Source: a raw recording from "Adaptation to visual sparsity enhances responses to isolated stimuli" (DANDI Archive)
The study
The authors image genetically targeted neurons of the motion-vision pathways in the optic lobe of living, head-fixed flies by two-photon microscopy while the fly views light and dark patterns. They ask whether and how these neurons adapt to stimulus sparsity, that is, whether contrast changes are rare and isolated or dense.

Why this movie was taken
It is one of many recordings, covering several ON (brightening) and OFF (darkening) pathway cell types, made to compare their responses; it was not chosen for what it shows and may be uneventful. Tm2 neurons, OFF-pathway medulla cells, express GCaMP6f (brighter = more calcium) in a 2-7-day-old female (w+; R28D05AD_UASGC6f; R82F12DBD_+). Top: fluorescence in one optical plane. Bottom: change from each pixel's clip median (grey none, white brighter, black dimmer). This is the first minute of 15 min: 195 frames, each averaging 4 raw frames, about 0.31 s apart at the stated 13 frames/s (the file also carries a conflicting rate of 3). Stimulus identity and times, scale and orientation are not recorded. Background was subtracted and the images smoothed; motion and bleaching were not further corrected. Speckle is photon noise; paired black and white edges may be tissue motion, and faint stripes stray stimulus light.

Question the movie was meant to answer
Does calcium in Tm2 neurons change during visual stimulation, and if so where, when and in which direction?

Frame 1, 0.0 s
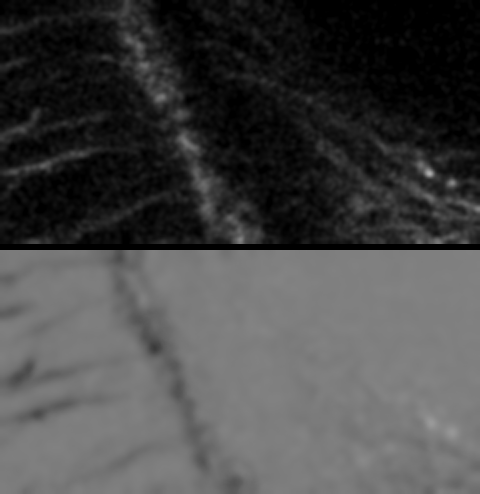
Tm2 neurons are columnar cells that carry visual signals from the medulla to the lobula. In other work, each receives strong input from the lamina neuron L2 (PMC4496578), depolarises mainly when its patch of the visual field darkens, and feeds T5 dendrites in the first lobula layer (PMC6338461), where OFF motion direction is first computed. Depolarisation lets calcium in, including at presynaptic terminals, so GCaMP6f gives a slowed readout of these graded responses. The experiment compares responses to rare and dense contrast changes, although stimulus times are unknown here.

The spaced, nearly parallel fibres are probably Tm2 neurites from neighbouring columns. They run into a continuous beaded band, a layer where the arbors of many columns align. Thin fibres leave its far side and converge in a looser tangle. Tm axons form arbors in medulla layers and then enter the second optic chiasm (PMC6797552), so the band is probably a proximal medulla layer and the tangle the chiasm, though no anatomical label confirms it.

The neurites and the whole band sit well below their clip median, so Tm2 calcium may be relatively low. A faint brighter edge beside the upper band means tissue displacement could contribute. Two bright spots in the distant tangle are slightly above median. One frame cannot show whether any of this is visually driven.

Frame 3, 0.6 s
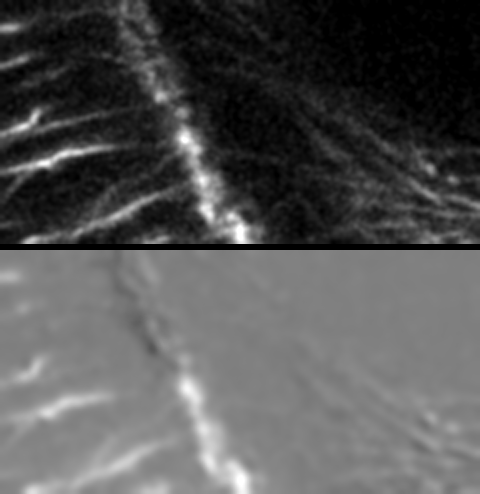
A subset of Tm2 columns has become active: calcium rises steeply within about 0.3 s in several neurites and in the adjoining stretch of the synaptic band, taking both from below to well above their clip median. Because fibres and band brighten together, the depolarisation probably spreads through each cell, including any terminals there.

The columns do not respond in unison. The middle neurite and its neighbouring band lead and then level off, while the lower neurite and the outermost upper ones keep climbing through 0.6 s. The far upper band stays near or below median. Neighbouring columns view neighbouring points in space, so this staggered pattern would fit darkening that reached their receptive fields at different times, though no stimulus record confirms it.

A focus shift alone is unlikely, since the distant tangle does not brighten comparably. Paired light and dark edges along the upper band do suggest slight tissue displacement there.

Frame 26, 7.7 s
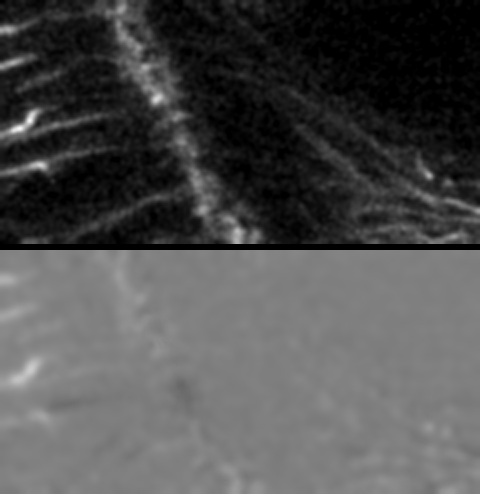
The middle and lower Tm2 columns hold high calcium for about 3.5 s, then lose most of it abruptly: neurites and band start to fall at about 3.7 s and drop together almost to their median between 4.0 and 4.3 s. GCaMP6f usually decays within a second, so the plateau probably reflects sustained or repeated calcium entry. The shared, step-like end suggests that whatever sustained the drive stopped for all these columns at once; calcium was then cleared by pumps and buffers.

The active set also shifts during the plateau. The middle neurite stays level and is highest near 3.1 s, whereas the lower neurite declines steadily from 0.6 s, to roughly a third by 3.1 s. An upper fibre and its side of the band, quiet earlier, rise from about 2.2 s, and the upper-middle band rises again at 4.6 s. A weaker rise at 5.2 s involves the hooked upper process, the lower neurite and parts of the band, but largely spares the middle neurite. By 6.5 s most are near median; at 7.7 s the hooked process and upper fibres are high again while the middle band dips slightly below.

This patchwork suggests separately driven columns and argues against bleaching, though small focus shifts could contribute to the hooked process's changes. Stimulus timing remains unknown.

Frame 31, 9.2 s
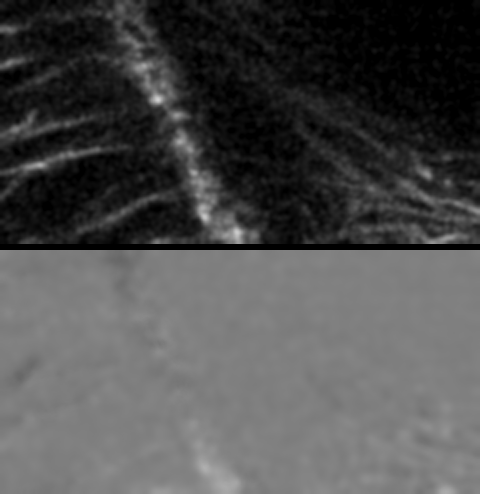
The Tm2 columns now produce a brief shared calcium transient, in contrast to the earlier plateau. The hooked process and outermost upper fibres were already up at 7.7 s. Between 7.7 and 8.0 s, calcium jumps in the middle neurite, the oblique lower neurite and the beads of the band beside them, most strongly at the band's lower end, and the hooked process reaches its own peak. The upper band rises only weakly. The beads are probably varicosities or terminals, where calcium entry could drive transmitter release.

The upper processes let go first: by 8.3 s the upper fibres are back at or below median and the hooked process has lost most of its excess, while the middle and lower neurites and the band below them are still at half their peak or more. These fall by 8.6 s, apart from a small rebound in the middle neurite at 8.9 s. By 9.2 s only the lower band stays slightly raised. This decay is close to GCaMP6f's own, so calcium entry was probably short.

The upper columns therefore both start and end before the lower ones. Darkening reaching columns in sequence would fit, but is unproven without stimulus times. The distant tangle shows no comparable rise, which argues against a field-wide brightness artefact.

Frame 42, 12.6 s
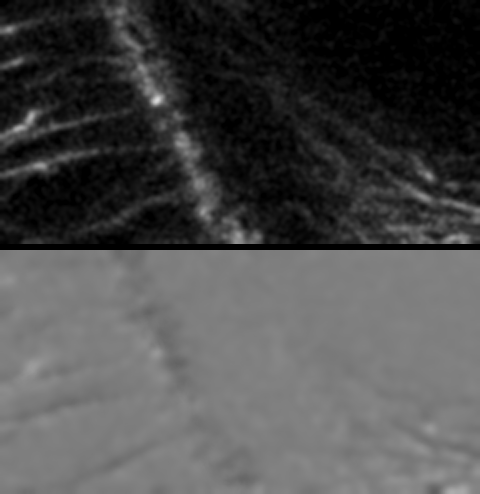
The Tm2 columns settle into a mostly quiet period after the transient, with calcium near or below median and no comparable shared rise. The lower band is last to let go: it stays raised through 9.8 s, extending slightly up the band, then falls just below median by 10.5 s. That is over a second after the other columns fell, so calcium entry there probably continued or restarted, rather than the indicator simply decaying slowly.

Later changes are small and local. The middle neurite brightens faintly at 11.1 s and loses it by 11.4 s; the upper band rises weakly at 11.1 and 12.0 s. By 12.6 s the middle and lower neurites and much of the band sit below median, consistent with Tm2 cells near rest or hyperpolarised, as brightening does to OFF cells in other work.

The hooked process is brighter at 12.6 s, but paired edges in the band and distant tangle show tissue movement, so I would not call this a response.

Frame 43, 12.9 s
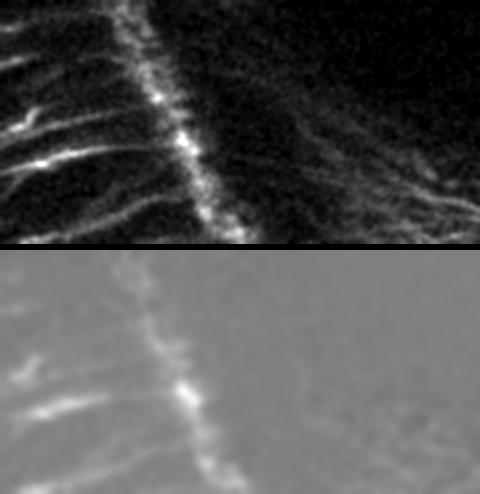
The middle and lower Tm2 columns leave their quiet period in a fast calcium rise: within one 0.3 s step the middle neurite goes from below to well above its median, and the lower neurite and the middle and lower band follow more modestly. The rise is strongest in the middle neurite and in the band's beads where it arrives, consistent with one strongly depolarised column loading its varicosities with calcium. The outermost upper fibres and their end of the band are only slightly raised so far, and the fibre just above the middle neurite gains little, so drive still differs between neighbours.

Calcium was also low in parts of these columns just before the rises at 0.6 and 8.0 s. Light giving way to darkness would produce that sequence, but this is a guess without stimulus times.

At 8.0 s the outer upper fibres were up before the middle and lower columns; here they are not, so the columns do not seem to be recruited in one fixed order. The hooked process also climbs clearly. Slight tissue shift is possible, but the band brightens without matching dark edges and the distant tangle shows no comparable rise, so calcium entry is the better explanation.

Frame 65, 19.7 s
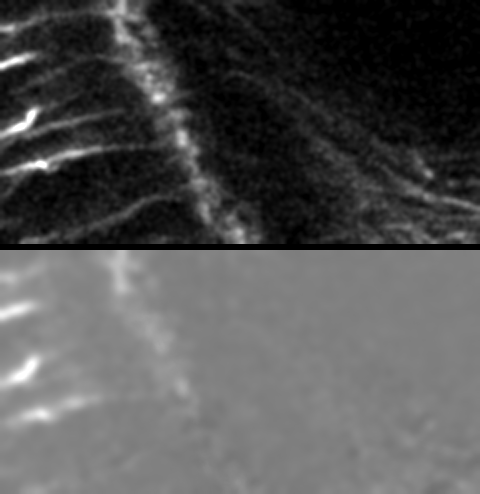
The calcium rise of 12.9 s moves on into the upper Tm2 columns before it ends. At 13.2 s the outermost upper fibres and their end of the band surge to their peak, several times above their level 0.3 s earlier, while the middle neurite, lower neurite and lower band have already lost a third to two thirds of their signal. The response thus ran from middle and lower columns to upper ones, opposite to 8.0 s. It fades by 13.8 s and is gone by 14.2 s, so calcium entry was probably brief. Over the next four seconds only small local rises appear, in the upper fibres and upper band at 15.1 s and the hooked process and upper fibres at 17.5 s. By 18.5 s the middle neurite and much of the band lie below median, consistent with relatively little calcium entry.

By 19.7 s calcium is high in the upper fibres, hooked process and middle neurite, and more modestly in the upper and middle band, while the lower neurite and lower band stay near median. This time the upper columns are first, or the only ones driven, again after a dip. The neurites now outshine the band, perhaps because their terminals lie out of plane or are only starting to load. The quiet distant tangle argues against a field-wide artefact.

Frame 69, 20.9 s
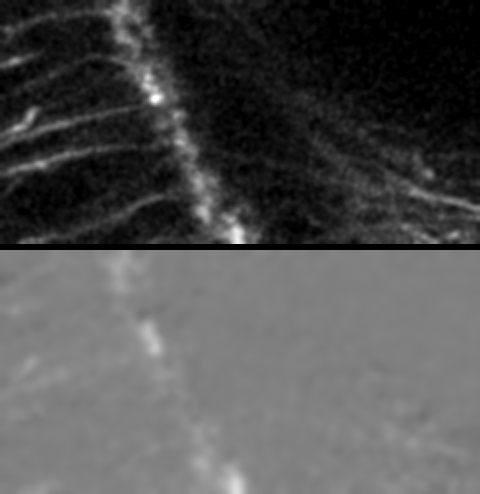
The Tm2 response seen starting at 19.7 s spreads to almost every column in view, then ends within about a second. At 20.0 s calcium surges in the middle neurite and along the whole band, most in the bead that neurite reaches, and rises in the lower neurite too. The lower columns were therefore late rather than spared, and the band was only starting to load.

The hooked process and the upper fibre above it are already falling as the others peak. They also led at 8.0 s, but the outer upper fibres came last at 12.9-13.2 s, so a faster response in those cells does not explain it. Darkening that crosses the receptive fields, sometimes one way and sometimes the other, would.

About half of the signal is lost by 20.3 s, the uppermost band staying high until 20.6 s, and the neurites are near median by 20.9 s, so calcium entry was probably brief. Beads where the fibre above the middle neurite arrives, and the lower band, stay raised. Local calcium entry or slower clearance could explain this, though slight movement may contribute.

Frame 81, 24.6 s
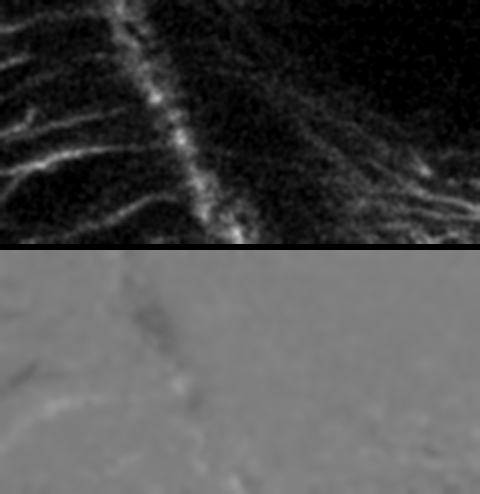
The Tm2 columns return to a mostly quiet state, with one local calcium event, and then calcium begins to rise modestly in one column. The upper beads that stayed raised at 20.9 s lose most of their signal by 21.2 s and the lower band by 22.2-22.8 s, so the late calcium there was cleared without spreading back into the neurites. At 21.2 s the bead patch where the middle neurite arrives rises again, and at 21.8 s it brightens strongly and almost alone, to over a third of its 20.0 s peak, while that neurite lies slightly below median; it is fading by 22.2 s and nearly gone by 22.5 s. Local calcium entry in terminals could explain this, as could arbors of cells whose fibres lie out of plane.

By 23.4 s nearly everything sits at median, and at 24.0 s the lower band and hooked process dip below. At 24.3-24.6 s the middle neurite and its bead rise faintly, with still fainter rises in the lower neurite and lower band, probably a weak depolarisation of these columns. The hooked process and upper-middle band stay below median, so the hooked process does not always lead. A slight focus shift could contribute.

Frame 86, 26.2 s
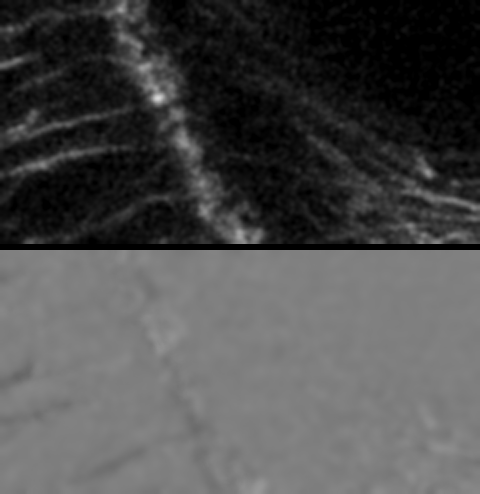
The Tm2 columns produce another large shared response; the faint rise at 24.3-24.6 s in the middle and lower columns may have been its onset, though it did not grow between those two moments. By 24.9 s calcium surges in the middle and lower neurites, the hooked process and most of the band, especially where the middle neurite arrives and just below.

The uppermost fibres and their end of the band rise further at 25.2 s, while the lower neurite has already lost most of its signal. Activity thus runs from lower and middle columns to upper ones, as at 12.9-13.2 s and opposite to 19.7-20.0 s. A fixed lag in each cell would not reverse, so differently timed visual drive is more likely, perhaps darkening crossing in another direction.

The middle neurite and band fade more gradually through 25.8 s, the upper-middle band last. By 26.2 s the hooked process and the middle and lower neurites lie slightly below median, consistent with reduced calcium entry after the response, though slight tissue movement may contribute. The distant tangle shows no comparable surge.

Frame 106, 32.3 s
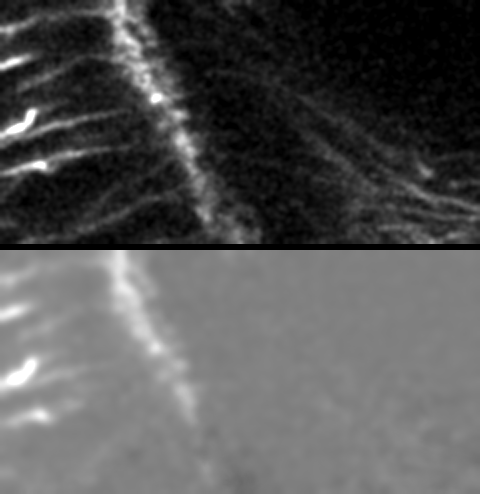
The upper and middle Tm2 columns end about five seconds of near-rest with one of the strongest calcium rises so far. Until then only small local changes appear: the hooked process brightens at 28.0-28.3 s and the middle neurite at 29.2 s. Many neurites and parts of the band dip at 30.2 s, though clear tissue displacement around 29-30 s may exaggerate this. At 31.4 s one upper fibre and the upper band flash up for a single frame and are back near median at 31.7 and 32.0 s, so this was a separate brief event in that column, not the start of the shared response.

That start comes at 32.0 s as a modest rise in the band around the middle neurite's arrival. By 32.3 s calcium is very high in the upper fibres, in the hooked process and in the side swelling on the middle neurite, and the band is loaded down to about where that neurite arrives. The lower neurite and lowest band stay near or below median.

Apart from that small early rise, the upper columns are well ahead of the lower ones, as at 19.7 s, so a dark feature may be reaching their receptive fields first. The strong signal in the hooked tip and the side swelling may mark varicosities with concentrated calcium entry. The distant tangle remains quiet.

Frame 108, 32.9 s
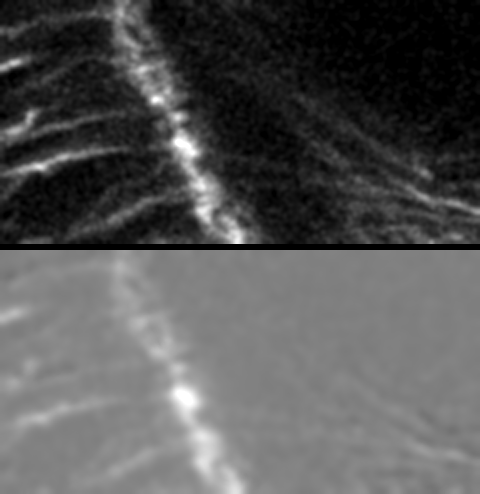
The Tm2 response sweeps on into the lower columns, then starts to end where it began. By 32.6 s calcium surges through the middle and lower band, peaking in the bead the middle neurite reaches. That neurite fills along its length and the lower neurite rises, while the uppermost band is already dimming. The lower columns, near median at 32.3 s, were therefore late rather than spared.

By 32.9 s the hooked process and upper band have lost most of their excess calcium, whereas the middle bead and lower band remain clearly raised. This upper-to-lower order resembles 19.7-20.0 s and would fit darkening crossing neighbouring receptive fields. Electrical spread within a cell should take only milliseconds, so the late bead loading probably reflects slower terminal calcium build-up or another cell's input.

One thin process in the distant tangle also brightens modestly and stays raised, so the tangle is not wholly silent; a small focus shift could contribute.

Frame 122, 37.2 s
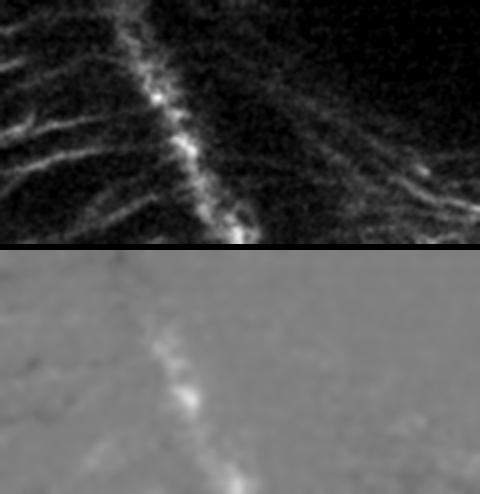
The Tm2 columns come down from the shared response into weaker, uneven activity, and then calcium rises again in the synaptic band without its usual partner neurites. Most of the band's excess is gone by 33.5 s. A modest rise in the hooked process and upper band follows at 34.2-34.5 s, then one in the bead where the middle neurite arrives at 35.1 s. That neurite stays raised to 35.7 s, dips at 36.0-36.3 s and is weakly raised again at 36.6 s, while the upper-middle band falls clearly below median. Calcium entry therefore probably recurs in one column as a neighbour's drops, although the tissue moves noticeably at times between 34 and 36 s.

By 37.2 s the upper-middle band, that bead and the lowest band are raised, the lower neurite slightly too, yet the middle neurite has fallen to just below median and the hooked process dips below. Varicosities loading before their fibres, or terminals of columns whose fibres lie out of plane, could explain this. The field is hardly displaced sideways at this moment, so calcium entry is the better explanation, but a focus shift remains possible because a faint process appears beside the lower neurite.

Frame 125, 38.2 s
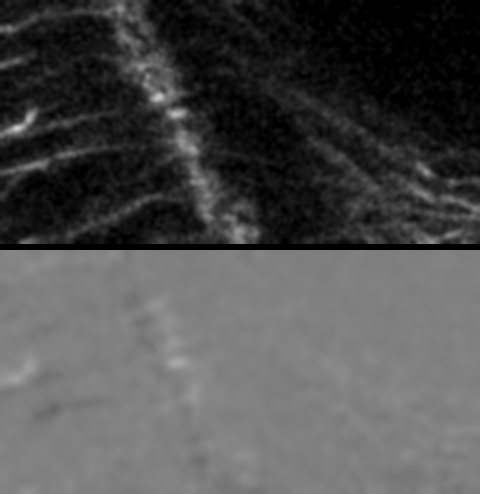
The Tm2 columns fire another brief, strong shared calcium transient, so the band's rise at 37.2 s was probably its real onset, not mainly a focus shift. By 37.5 s calcium surges along the band, most in the bead where the middle neurite arrives, and fills that neurite, the hooked process and the lower neurite. The band brightened before its fibres, perhaps because calcium channels concentrated in varicosities load them sooner.

By 37.8 s the lower neurite and lower band have lost most of their signal, while the uppermost fibre and its end of the band have risen further. This lower-to-upper order resembles 24.6-25.2 s and reverses 31.4-32.6 s, strengthening the case for differently timed visual drive over fixed lags.

By 38.2 s only the hooked process and a few beads stay slightly raised, and the middle neurite dips below median, consistent with reduced calcium entry, though paired edges suggest slight movement. One thin process in the distant tangle rises weakly at 37.5 s and fades too, possibly sharing this drive.

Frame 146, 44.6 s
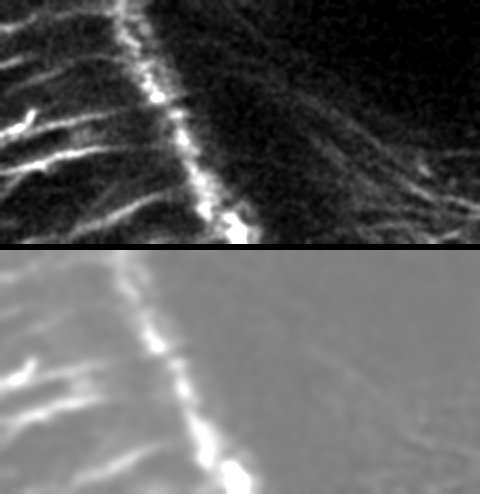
The Tm2 columns spend about five seconds near rest and then join in one of the broadest calcium rises so far, again recruited from the upper side. The middle neurite and the fibre above it brighten modestly at 39.4 s. By 41.2 s both, the hooked process and much of the band are below median, consistent with reduced calcium entry. A patch of upper-middle band rises alone at 42.5 s, perhaps one column's terminal, though a small focus shift could contribute.

At 44.3 s calcium surges in the upper fibres, the hooked process, the fibre above the middle neurite, the middle neurite itself and the upper and upper-middle band, while the lower neurite and lower band have barely left median. By 44.6 s these lower parts fill too and the lowest band becomes the strongest, as the outer upper fibres and uppermost band begin to dim. This upper-to-lower order repeats 19.7-20.0 and 32.3-32.6 s, and would fit darkening crossing neighbouring receptive fields the same way.

A diffuse rise between the neurites probably comes from active Tm2 processes out of plane. The distant tangle barely changes, which argues against stray stimulus light.

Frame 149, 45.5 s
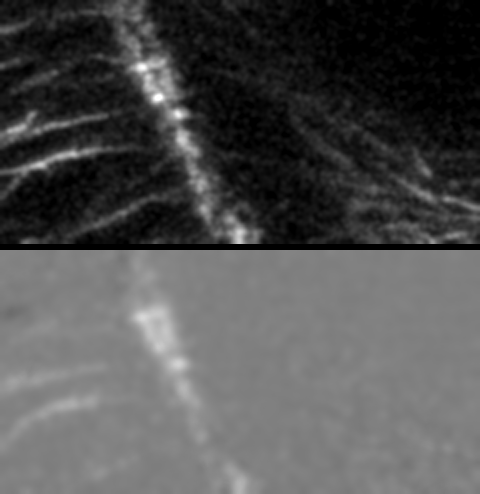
The Tm2 columns end their broad response unevenly: calcium clears first from the outer upper and lower columns and lingers in the upper-middle band. Between 44.6 and 44.9 s the lower neurite and lowest band lose much of their signal, while the upper-middle beads, among the first to load, rise a little further to a peak. The uppermost band fades over the same period. This is a prolonged local response added to a sweep from upper to lower columns, lasting about 1.5 s at half height against about 0.5 s in the lower band. Longer or repeated drive to one or two columns, or slower calcium build-up in their terminals, could explain it.

By 45.5 s the lower neurite is near median and the hooked process has lost most of its excess. The middle neurite and the fibre above it remain slightly raised and the upper-middle band clearly so. Calcium entry there probably lasted longer, although slower clearance is possible and the patch's changing bead pattern hints at a small focus shift. The diffuse signal between the neurites fades alongside them, supporting out-of-plane Tm2 processes as its source.

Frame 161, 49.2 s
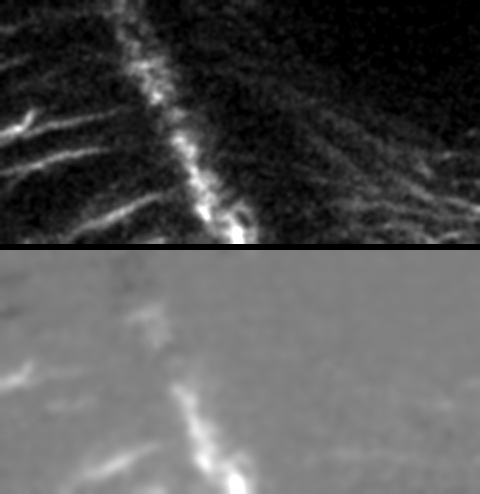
The Tm2 columns return to rest for about three seconds, then a new calcium rise begins mainly in the lower columns. The middle neurite and hooked process dip below median by 46.2 s, while the upper-middle band, last to clear, reaches about median by 46.8 s. Its quick loss argues against lasting slow clearance and fits calcium entry that simply ended later there. By 48.6 s the middle neurite, the fibre above it and much of the band sit below median, consistent with little calcium entry.

Within the next 0.6 s calcium surges in the lower neurite and in the band from where the middle neurite arrives downward, strongest at its lowest end. The hooked process also rises, but the middle neurite and upper-middle band rise only modestly, and the uppermost band stays slightly below median. Drive is therefore selective, or is reaching the lower columns first, as at 24.9 and 37.5 s. A faint rise in one distant process could reflect a slight focus shift, which would not explain the lower columns' surge.

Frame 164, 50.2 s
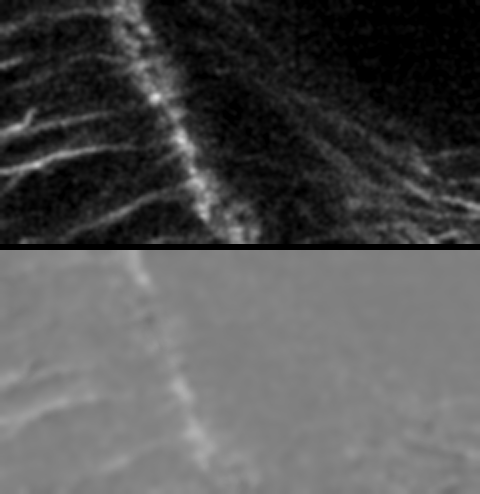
The Tm2 response moves from the lower columns into the middle and upper ones, then ends within a second. By 49.5 s calcium surges in the hooked process, the fibre it joins, the middle neurite with its side swelling, and the upper and uppermost band, while the lower neurite has stopped rising and the lowest band is already falling. The upper columns were therefore late, not excluded by selective drive. Everything fades at 49.8 s, and by 50.2 s only modest excess remains in the middle neurite and parts of the band, consistent with brief calcium entry.

This lower-to-upper order matches 12.9, 24.9 and 37.5 s, each about 12 s apart, while the upper-first responses near 8, 20, 32 and 44.5 s also lie about 12 s apart. Every shared response after the opening plateau falls into one of these two interleaved series. The strict alternation suggests a repeating stimulus, perhaps a dark feature crossing these receptive fields in opposite directions, although stimulus times are still missing. Slight movement affects the distant tangle, but cannot explain the columns' sequence.

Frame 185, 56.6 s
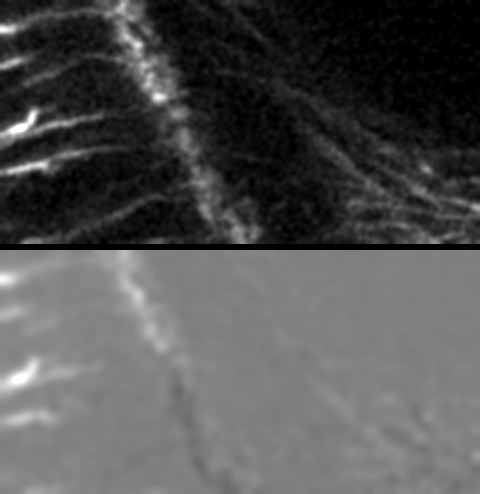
The Tm2 columns rest for about five seconds, then respond again from the upper side. At 53.5 s calcium is low in the middle neurite, the hooked process and the upper-middle band, though the tissue moves around 53 s. A lone bright patch at the band's lowest end at 55.4 s is gone by 55.7 s; one terminal may have been briefly active there, or tissue moved.

By 56.6 s calcium is very high in the upper fibres and the hooked process, clearly raised in the middle neurite out to its side swelling, and the upper band is loaded. The lower neurite stays near median and the lower band slightly below, perhaps exaggerated by a small shift. The middle neurite's excess fades toward the band, so its terminal has probably not yet loaded, as at 32.3 s.

This start falls about 12 s after the upper-first response at 44.3 s, which itself followed 32.3 s by 12 s. The columns thus keep both the period and the order predicted by the earlier responses. This strengthens the case for a repeating, alternating stimulus, though its identity remains unrecorded.

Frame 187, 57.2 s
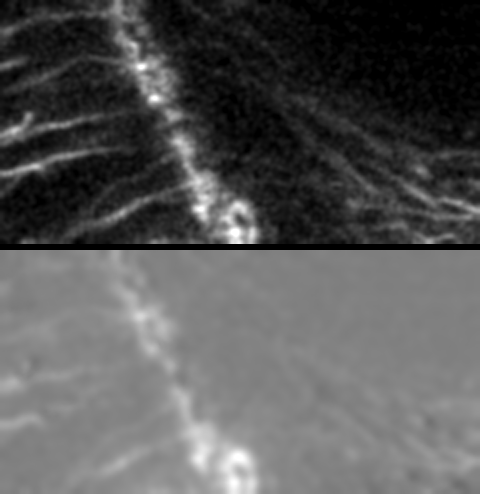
The Tm2 response sweeps from the upper columns into the lower ones and ends first in the upper neurites. By 56.9 s calcium surges along the whole band, including the lower part that was below median 0.3 s earlier, and the lower neurite fills as well. The outermost upper fibre is already dimming, while the hooked process stays high, so the band loads after the upper neurites, as at 19.7-20.0 and 32.3-32.6 s.

By 57.2 s the hooked process and upper fibres have lost most of their excess and the upper band is only modestly raised. Calcium remains clearly high in the lowest band, where beads ring a dim core, perhaps terminal branches around an unlabelled neurite.

This completes another upper-first sweep, after those near 8, 20, 32 and 44.5 s, and it again follows a lower-first one, at 49.2-49.5 s. Alternating visual drive explains this better than fixed differences between cells. Slight tissue movement at 57 s could alter single beads but cannot explain the sequence.

